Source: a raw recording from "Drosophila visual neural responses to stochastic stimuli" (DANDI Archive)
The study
The authors alter ion channel expression in single cell types of the fly motion-detection circuit and ask how the timing of excitatory and inhibitory inputs relates to the speed tuning of direction-selective T4 (light edges) and T5 (dark edges) cells.

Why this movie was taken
By its label (T4T5_GC6f_CacRNAi_IsolatedBars) it is a genetic control, a female carrying the cac (calcium channel cacophony) RNAi transgene with no target cell type, for comparison with flies in which CT1 is targeted. Two-photon imaging (930 nm) of the optic lobe of a living fly; T4 and T5 express GCaMP6f, brighter when calcium rises. Left: fluorescence, fixed contrast. Right: dF/F against each pixel's 25th percentile in this clip, -35.1% (black) to +463.3% (white), dim pixels damped. The session used visual stimuli, including isolated bars; what was shown in this clip, and when, is not stored. Stripes or uniform flicker are probably stray stimulus light. The clip is the first 780 of 12762 raw frames, 4 averaged per frame (195 frames, about 0.31 s each, 0-59.69 s, assuming 13 Hz). The stored data appear already motion-corrected, so jumps and black margins are possible; bleaching is uncorrected. Scale is unknown; orientation may be rotated or mirrored.

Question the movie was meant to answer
Where and when, if at all, does calcium change in T4 and T5 neurons of this control fly during the visual-stimulus session?

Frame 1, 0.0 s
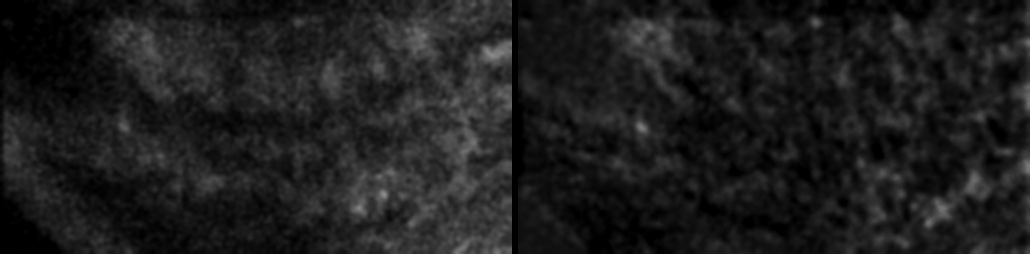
T4 and T5 neurons, the fly's first strongly direction-selective cells, are near rest here, with most of the labelled tissue close to its own low calcium level. From other work, T4 dendrites in the medulla read moving light edges and T5 dendrites in the lobula read dark edges. Each compares excitation and inhibition arriving with different delays from neighbouring points in space, and sends its axon to one of four lobula plate layers, one per direction of motion. CT1, a wide-field inhibitory cell, supplies part of that inhibition. This control carries the cac RNAi transgene without a driver, so CT1 should keep its calcium channels and the circuit should be near normal. When a suitable edge or bar crosses a cell's receptive field, depolarisation should let calcium in and GCaMP6f should brighten.

The neurites form faint bands separated by darker tissue, probably neuropil layers, though I cannot tell dendrites from axon terminals. A few sites sit modestly above baseline: a cluster of puncta, an isolated spot and a diffuse patch in another band. They could be weak spontaneous activity, the tail of an earlier response, or noise in dim tissue; one frame cannot decide. No coordinated response is evident yet.

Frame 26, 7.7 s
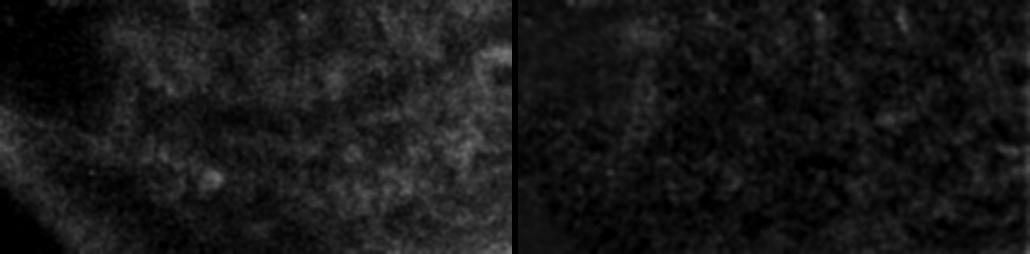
T4 and T5 settle toward their resting calcium level over these eight seconds, and no layer or group of neurites fires a clear response. The puncta and the isolated spot that stood above baseline at the start are gone or much weaker within about a second. That would suit the tail of a brief calcium rise, since GCaMP6f decays over a few hundred milliseconds, but noise or a small shift of the tissue would look the same.

A faint, patchy elevation across one side of the labelled neuropil lasts until about 4 s, then drops by about 5 s. Its grain of paired light and dark edges suggests slight tissue movement, and bleaching could add to the decline, so I would not call it the end of a visual response. One compact spot in the lower band stays bright in fluorescence yet near its own baseline, so it is probably a neurite or varicosity rich in indicator, not an active one.

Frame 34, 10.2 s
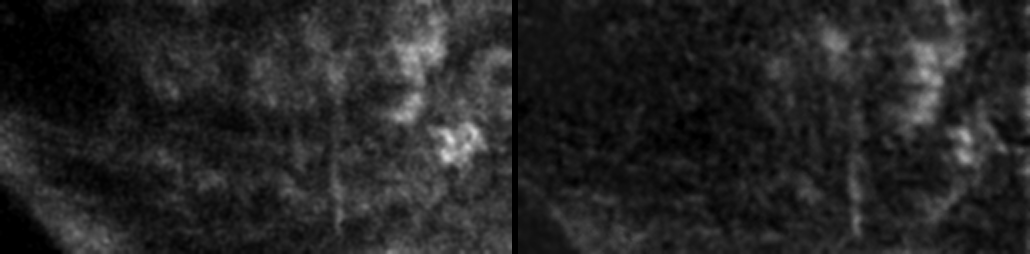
T4 and T5 now produce the first clear calcium response of the clip, confined to one part of the neuropil while most labelled tissue stays near rest. It builds in stages: a granular patch in the lower band brightens weakly from about 8.6 s and fades by 10.2 s. A thin, straight process beside it lights up by 8.9 s and stays lit, probably a neurite linking layers. Between 9.2 and 9.8 s a much stronger patch appears in the upper band, with a compact cluster between the bands. By 10.2 s both have strengthened and the upper patch has spread deeper.

Such local, staggered activity suits a bar or edge reaching the receptive fields of neighbouring cells, because the optic lobe is retinotopic. The stimulus log is missing, but five other flies recorded in the same kind of session also leave rest at about 8 to 9 s, so a visual cause is likelier than spontaneous firing. The tissue shifts only slightly in these frames, which might sharpen the thin process but cannot explain the large patches.

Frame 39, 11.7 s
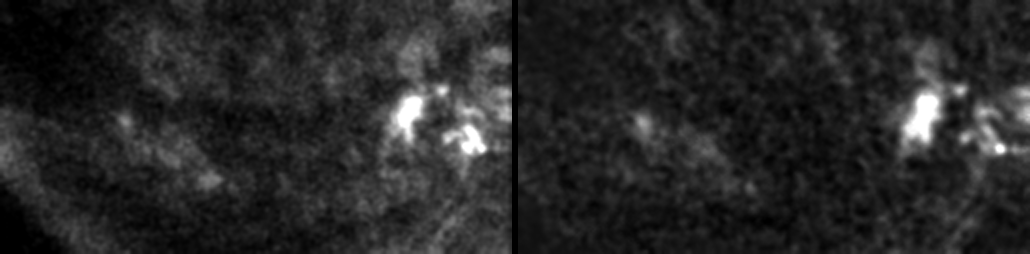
A subset of T4/T5 neurites now fires far more strongly than anything earlier in the clip. The deeper part of the upper-band patch, facing the gap between bands, brightens sharply between 10.5 and 10.8 s, reaches the top of the dF/F scale by 11.1 s and is still there at 11.7 s, while the shallower part fades. Alongside it, the compact cluster resolves into bright puncta joined by a curved process, probably varicosities on active neurites. Another patch at the edge of the imaged area peaks near 11.1 s and then weakens. The deep patch saturates the scale, so its true peak and any slow decay are hidden. Staying this high for over half a second makes continued calcium entry likely, but slow clearance from a higher peak could look the same.

Meanwhile the thin process and its neighbouring upper-band patch fade, and a distant part of the lower band starts weakly at 11.4 s, extending along the band by 11.7 s. This handover suits a stimulus recruiting different retinotopic positions or direction-tuned subtypes.

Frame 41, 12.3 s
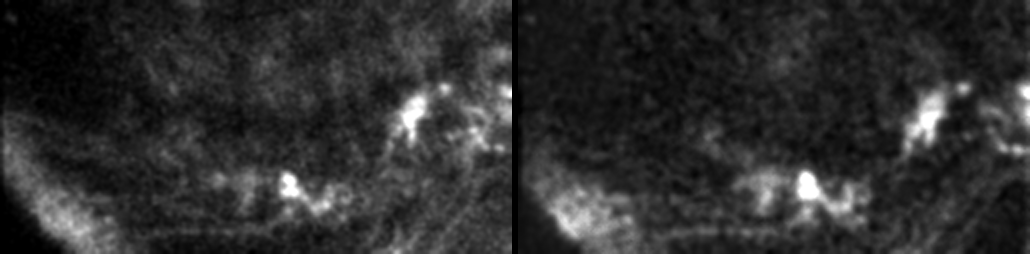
A wave of calcium entry now sweeps along the lower band, recruiting neighbouring T4/T5 arbors in turn. The weak activity of 11.7 s gives way at 12.0 s to a strong branched patch farther along, with a smaller one beside it. By 12.3 s the first has dimmed, the second has risen to the top of the dF/F scale, and curved branches beyond it have lit up. Each site rises within about 0.3 s. This ordered advance through discrete arbors is the clip's best evidence so far for a bar or edge crossing successive retinotopic positions.

The earlier upper-band patch dims by only about a quarter, so its calcium outlasts this passing wave. The opposite tissue margin fires too: its far stretch leads at 12.0 s and the stretch nearer the active arbors leads at 12.3 s, so a matching wave runs along it in the same sense. The margin's outline does not move as it brightens severalfold, which makes calcium a better explanation than tissue movement. By 12.3 s a thin process runs from there toward the active arbors, possibly an axon linking two neuropils. The margin may hold the dendrites or another neuropil of the same circuit, but its identity is a guess.

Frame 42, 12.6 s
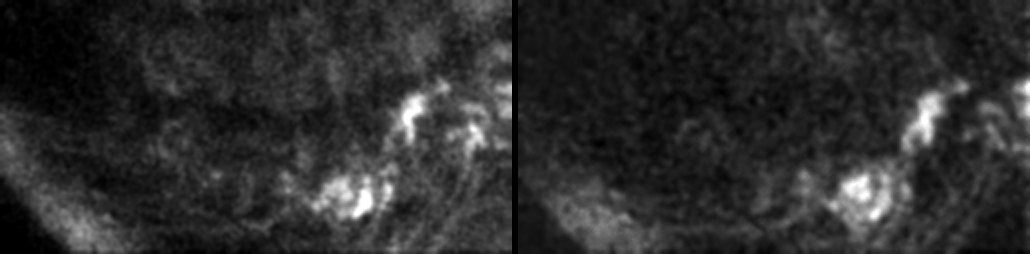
The calcium wave moves one step farther along the lower band, toward the upper-band patch. Arbors that were only beginning to brighten as curved branches at 12.3 s are now strongly active, forming a rounded cluster with a bright core and a beaded, curved neurite around its far side. The site that led at 12.3 s has lost well over half of its rise but is not yet at baseline, and the arbors behind it have faded further. This strengthens the idea of a bar or edge moving across retinotopic positions and driving each group of T4/T5 cells only briefly.

The fall amounts to a half-time of roughly 0.2 s. In mouse cortex GCaMP6f signals halve in about 0.14 to 0.35 s after a visual stimulus ends (PMC4177405), so the end of calcium entry is enough to explain it without any change of focus. The opposite margin dims as well, as it should once the wave has passed along it. The upper-band patch stays bright, so its neurites are still holding calcium high, or clearing it more slowly.

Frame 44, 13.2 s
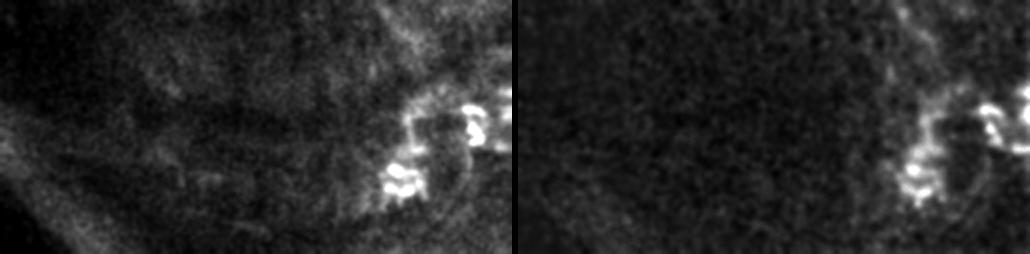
The calcium wave keeps moving along the lower band and now reaches the foot of the upper-band patch. At 12.9 s the T4/T5 arbors just beyond the rounded cluster peak near the top of the dF/F scale. By 13.2 s the lead has passed to a smaller group of bright varicosities farther on, joined to the upper patch by lit neurites. The arbors that led at 12.6 s have lost about half their rise by 12.9 s and are near baseline by 13.2 s, so each site is active for well under a second. The upper patch keeps its place throughout, so tissue drift cannot explain the advance, which fits a moving bar or edge driving retinotopic neighbours in turn.

The upper patch loses much of its signal by 13.2 s, while looped neurites across the gap, near the edge of the imaged area, strengthen and hold. The shallow part of the upper band above it also starts to brighten at 13.2 s. They may be other positions or direction subtypes. The opposite margin returns toward baseline, with its own wave now past.

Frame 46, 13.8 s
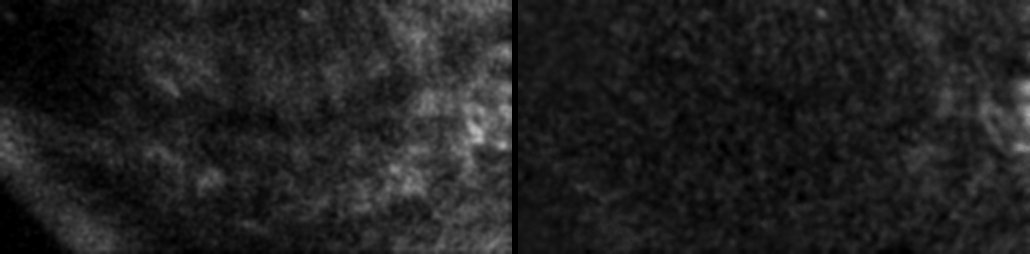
The T4/T5 response now collapses, and calcium returns to near rest roughly in the order the sites were recruited. The varicosities that led the wave at 13.2 s lose about half of their signal by 13.5 s and are only weakly raised by 13.8 s, as are the neurites joining them to the upper patch. The looped neurites nearer the edge of the imaged area dim only moderately at first, then fall to a weak remnant, with the last clear signal at the very edge.

One late site joins before the end: shallow upper-band neurites, already rising at 13.2 s, peak at 13.5 s and then halve by 13.8 s. No further arbor in the lower band takes over, so the drive has probably ended or moved to positions beyond the imaged area, as a bar leaving these receptive fields would do. Once calcium entry stops, buffering and extrusion clear the rise, with GCaMP6f lagging behind; halving in about 0.3 s is within the indicator's usual range.

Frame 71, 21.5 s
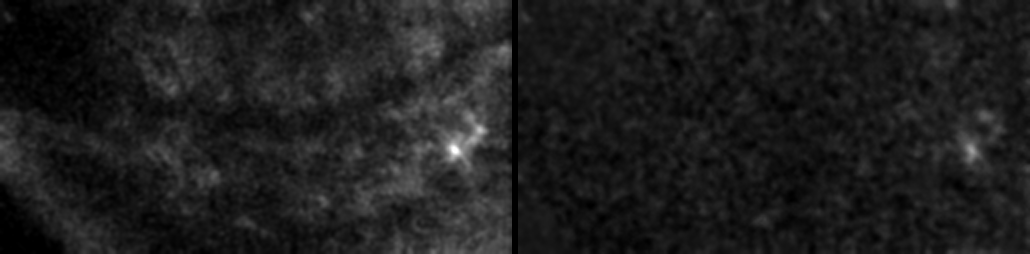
T4 and T5 are mostly back at rest, and no second wave crosses the arbors during these eight seconds. The looped neurites that were last to stay active have lost their signal by 15.1 s. That completes the recovery and supports the idea that the drive was brief or had moved beyond the imaged area.

One small branched neurite cluster, near the gap between the bands, does rise modestly above its baseline. It is clear at 16.3 s, weak and blurred at 17.8 s, then stronger from 19.1 s, with a bright core and short beaded branches still lit at 21.5 s. Its neighbours stay quiet, so this could be sustained or repeated spontaneous calcium entry in one or a few cells. A small focus change is at least as likely, because the cluster sharpens as it brightens and may be rich in indicator. A broad margin brightening at 15.1 s is gone by 16.3 s; with no spread into nearby arbors, it could be either movement or brief activity.

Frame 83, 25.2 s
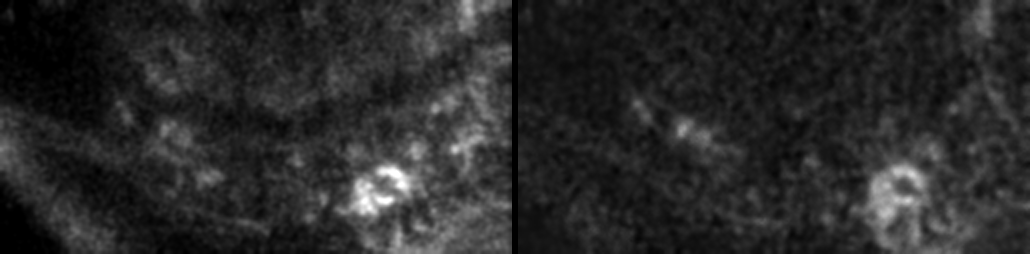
T4 and T5 begin a second wave of calcium entry, about twelve seconds after the first. At 24.0 s a weak streak lights up across the far part of the lower band, and a chain of spots there stays modestly active. By 24.6 s a compact pair of varicosities farther along is near the top of the dF/F scale. By 25.2 s it has faded and the lead has passed to a neighbouring arbor toward the branched cluster, where active neurites form a ring around a quiet core, perhaps an unlabelled or silent profile. This brief, stepwise handover follows the same part of the lower band as the first wave, away from the gap, and runs the same way. Other flies in the same kind of session also respond at about 24 to 25 s, so a repeated sweep of a bar or edge is likelier than spontaneous activity.

Faint light in the tissue-free corner, probably stray from the screen, rose during the first wave, stayed up, and is now falling. A light edge then and a dark edge now would fit, driving T4 and T5 cells of one preferred direction in turn, but this is a guess.

The branched cluster peaks at 22.8 s, together with a patch across the gap, then fades to near baseline by 25.2 s. Its shared peak makes real calcium entry somewhat likelier than I judged at 21.5 s, although a focus shift could still contribute.

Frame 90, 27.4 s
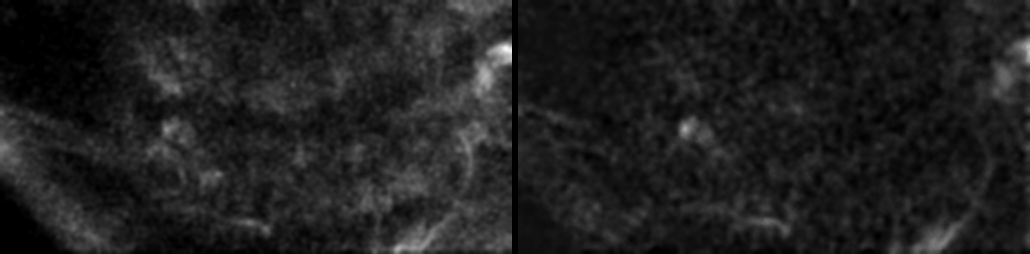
The second calcium wave takes one more step and then dies out, leaving most T4/T5 arbors near rest. At 25.5 s the ring of active neurites has lost about half its signal, while small clusters just beyond it, toward the edge of the imaged area, brighten less strongly. The tissue margin on that side brightens in step, peaks at about 25.8 s and stays raised as the clusters fade to diffuse traces; by 26.5 s the clusters are at baseline. This brief activation of neighbours in turn again fits a bar or edge leaving successive receptive fields, though calcium and movement are hard to separate at the margin.

The chain of spots farther back along the band behaves differently. It stepped up to more than twice its earlier fluorescence within about a second as this wave began. It then narrows to a compact pair and stays nearly constant to 27.4 s. Wave-driven arbors fall within a few tenths of a second, so a lasting change of focal plane is the likelier cause, though sustained calcium is possible. At the edge of the imaged area, a new site brightens strongly at 27.1 s and persists. It could be a late responder, but it is cut off by the border and thin processes sharpen at the same time, so tissue movement may contribute.

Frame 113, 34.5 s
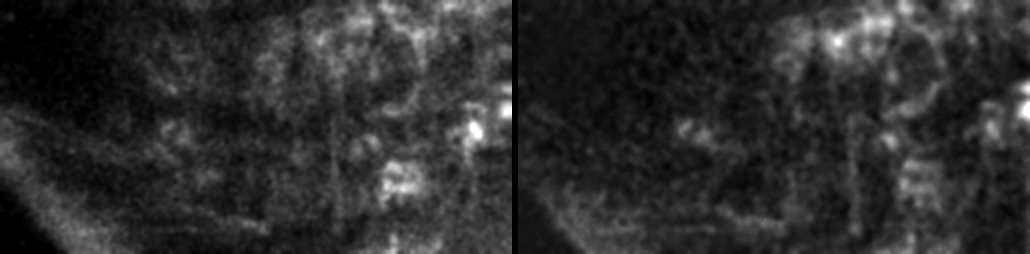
T4 and T5 rest for about six seconds and then enter the broadest calcium response so far, with both bands active together. The site at the edge of the imaged area fades by 29.8 s, so its late activity was brief. Most arbors stay near baseline until 33.2 s. Recruitment then has a clear order: a lower-band patch and the foot of a thin, straight process light up at 33.5 s, the whole process and the upper-band patch at its far end by 33.8 s, and the upper band widens at 34.2 s. By 34.5 s a wide stretch of it is bright, alongside a looped neurite and separate clusters at the edge of the imaged area. The upper band shows the largest relative rise.

The same process and much the same lower and upper positions opened the first response at 8.6 to 9.8 s, about 24.5 s earlier, and other flies in the same kind of session also respond at about 33 to 34 s. A recurring visual stimulus is therefore likelier than a spontaneous burst. The opposite margin also brightens by 34.5 s. The compact pair of spots stays modestly bright throughout, unlinked to this response, which favours indicator-rich neurites or a focus effect over wave-driven activity.

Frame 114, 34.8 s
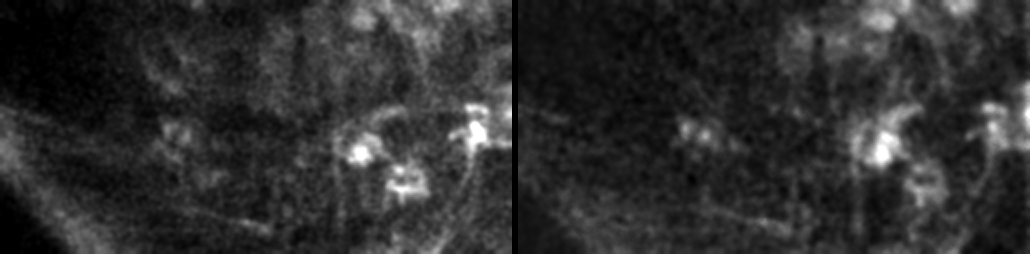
The T4/T5 response changes hands within a single 0.3 s step: the upper band loses much of its calcium signal while a compact group of neurites between the bands becomes the strongest site. That group was only a weak spot at 34.5 s. It now holds two bright, probably varicose cores near the top of the dF/F scale, with a curved process leading away and fainter neurites alongside. The adjacent lower-band cluster changes little, so the new calcium entry is local to one or a few cells.

At the edge of the imaged area, a separate arbor also strengthens, with a thin process running from it. The broad activity at 34.5 s was therefore partly a brief stage in a sequence, which again suits a moving bar or edge. The upper band's fall by about a third in 0.3 s is within what GCaMP6f can follow once calcium entry stops, so no change of focus is needed to explain the handover.

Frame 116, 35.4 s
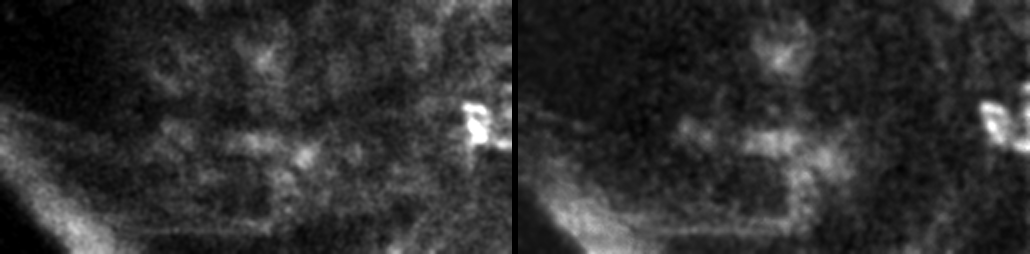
The third calcium wave now advances along the band in the opposite direction to the first and second waves. The T4/T5 neurites that led at 34.8 s give way at 35.1 s to a neighbouring multi-lobed arbor near the top of the dF/F scale. By 35.4 s that arbor has dimmed, while weaker, more diffuse patches farther along have risen. The reversed wave also takes a different path: it follows the part of the lower band that faces the gap, whereas the first two waves ran through the part away from it. In other work T4 and T5 axons end in four lobula plate layers, one per direction, and adjacent layers carry opposite directions (PMC5582866, PMC7069908). Two such neighbouring layers would explain both the reversal and the shift in depth, though the neuropil's identity is not certain here.

A separate upper-band patch also lights up at 35.4 s, roughly level with the new lower patches, as if matching retinotopic positions in two layers were driven together. The arbor at the edge of the imaged area stays bright, so its calcium outlasts the passing wave. The opposite margin and a thin process running from it brighten strongly in step with the wave, from the near stretch outward, the reverse of the first wave, so they are probably active neurites and not moving tissue.

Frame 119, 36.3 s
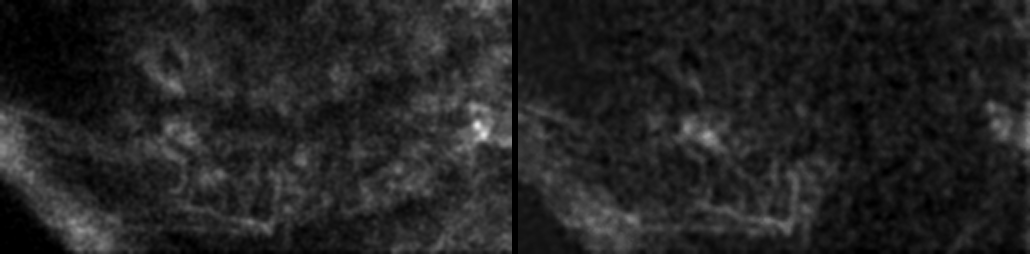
The third calcium wave reaches its last visible T4/T5 arbors and then decays. At 35.7 s the diffuse lower-band patches give way to a brighter elongated stretch farther along, while a compact group of varicosities lights up nearer the thin process from the opposite margin. These two fronts probably represent separate layers or direction subtypes. By 36.0 s only the leading end of the stretch remains active, and by 36.3 s it has shrunk to a small cluster. The opposite margin finishes with it: its far stretch peaks at 35.7 s, and the whole margin then fades. That continued advance, with calcium clearing behind it, supports a bar or edge crossing retinotopic neighbours.

The upper-band patch fades by 36.0 s, slightly ahead of the lower one. The arbor at the edge of the imaged area declines more gently, losing about a quarter of its signal by 35.7 s and keeping nearly half at 36.3 s, so it does outlast each passing site. Thin, branching processes stay faintly lit and look sharp at 36.3 s, which could be slower calcium clearance or a small focus shift.

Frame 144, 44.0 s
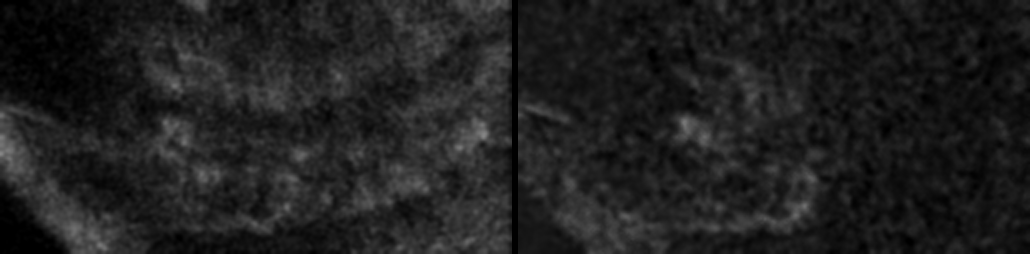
After the third wave, T4/T5 activity narrows to a compact arbor beside the gap between the bands, probably the branched ending of one or a few cells. It rises weakly at 37.2 s, peaks at about 37.8 s as the neighbouring site at the edge of the imaged area falls to baseline, and keeps its place and lobed shape. It sags, recovers briefly at 39.7 s, drops by half at 40.0 s and is silent by about 41 s. At 38.5 s a second cluster across the lower band flashes for a single 0.3 s frame and is almost gone by 38.8 s.

Unlike the sites that handed over within 0.3 s, the compact arbor holds calcium high for about 2.5 s. Prolonged or repeated calcium entry is likely, and the late recovery favours repeated entry. Most other flies in the same kind of session show a small extra peak at about 37 to 39 s, so a stationary or slow stimulus is likelier than spontaneous activity. Its persistence in one place, then loss, argues against drift.

The thin processes and a lower-band loop that sharpen by 42.8 s, then blur, rise only weakly, so a focus shift is likelier there. The compact pair stays modestly bright, again independent of this event.

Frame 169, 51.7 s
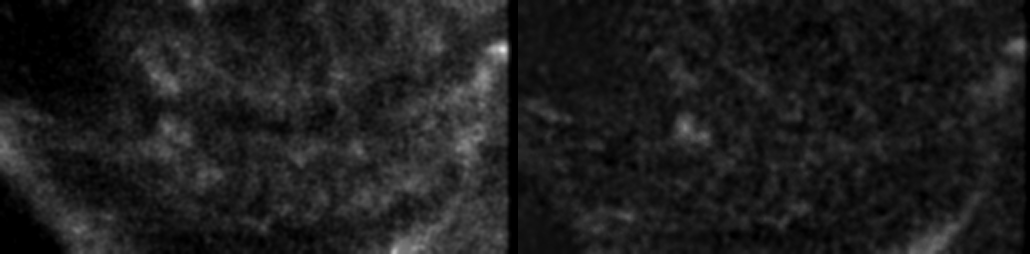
T4 and T5 fire a fourth calcium wave, which sweeps along the gap-facing part of the lower band in about 1.5 s. At 46.8 s an upper-band streak, a spot at the gap and a lower-band cluster light up together. At 47.1 s a compact arbor between the bands leads near the top of the dF/F scale, at 47.4 s its neighbour farther along, and at 47.7 s a strong branched site at the head of the lower-band loop. By 48.0 s the front is a diffuse stretch reaching the compact pair. Each site leads for about 0.3 s and has lost most of its signal within 0.6 s. The wave takes the same path, in the same direction, as the third wave and runs opposite to the first two, so one pair of T4/T5 subtypes with a shared preferred direction was probably driven twice. Other flies in the same kind of session also respond at about 45 to 48 s, which makes a moving bar or edge much likelier than a spontaneous burst. Faint light in the tissue-free corner is falling, as in the second wave, so a dark edge is a reasonable guess.

The beaded limb of the loop rises with the front, stays lit until 48.6 s and is fading by 48.9 s, so it contains active neurites, not just a focus change as I favoured at 44.0 s. The compact pair also brightens briefly as the front arrives. The opposite margin rises only weakly this time. By 51.7 s the lower band is near rest, with brightness left on the nearer tissue margin and at the edge of the imaged area, where late activity and movement cannot be told apart.

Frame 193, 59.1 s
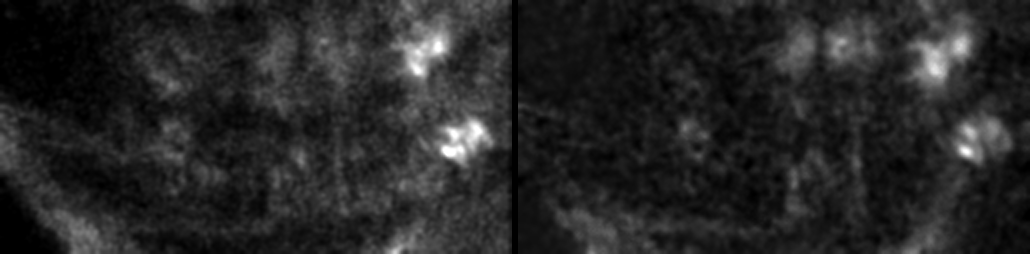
T4 and T5 rest for about five seconds, then enter another strong calcium response that spans both bands. From 57.5 s a lower-band patch and a thin, straight process crossing between the bands light up moderately. The upper-band patch at the far end of the process follows from 57.8 s and strengthens at 58.2 s. At 58.5 s a branched upper-band group nearer the edge of the imaged area and a lobed arbor farther along the lower band begin to rise, and both are strong by 58.8 s. By 59.1 s the first lower patch has faded, the two new arbors are very bright, and weaker upper-band patches trail behind.

The same process and band positions opened the responses at 8.6 and 33.5 s, so this recruitment recurs about every 24.5 s, and other flies in the same kind of session respond at about 57 to 58 s as well. A repeating visual stimulus, such as a bar or edge reaching nearby retinotopic positions in two layers, therefore fits better than spontaneous activity. The brightening of the near tissue margin left from before fades by 54.2 s without spreading into the band. A small cluster elsewhere in the lower band stays modestly bright and slowly weakens, apparently unrelated to this response.

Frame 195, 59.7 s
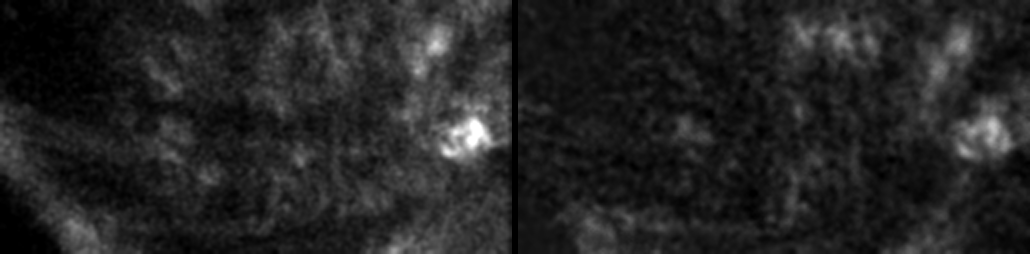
The T4/T5 response starts to decay in the upper band while calcium shifts within the lobed lower arbor, away from the patches that trail behind. At 59.4 s the arbor's inner varicosities are still at their peak as its outer lobe, nearer the edge of the imaged area, strengthens into a ring. By 59.7 s the inner ones have dimmed sharply and the outer lobe leads, still close to its maximum. Neighbouring terminals or branches are probably being driven in turn, as a bar or edge still advancing would do.

The branched upper group loses about two-thirds of the signal in its inner part between 59.1 and 59.7 s, while its outer part fades only a little, so activity shifts outward there as well. As at 36.0 s, the upper band declines ahead of the lower, perhaps reflecting different direction subtypes. Halving in about 0.3 s is within the usual range for GCaMP6f, so the fall need not involve focus. The clip ends with this arbor active and its recovery unseen.

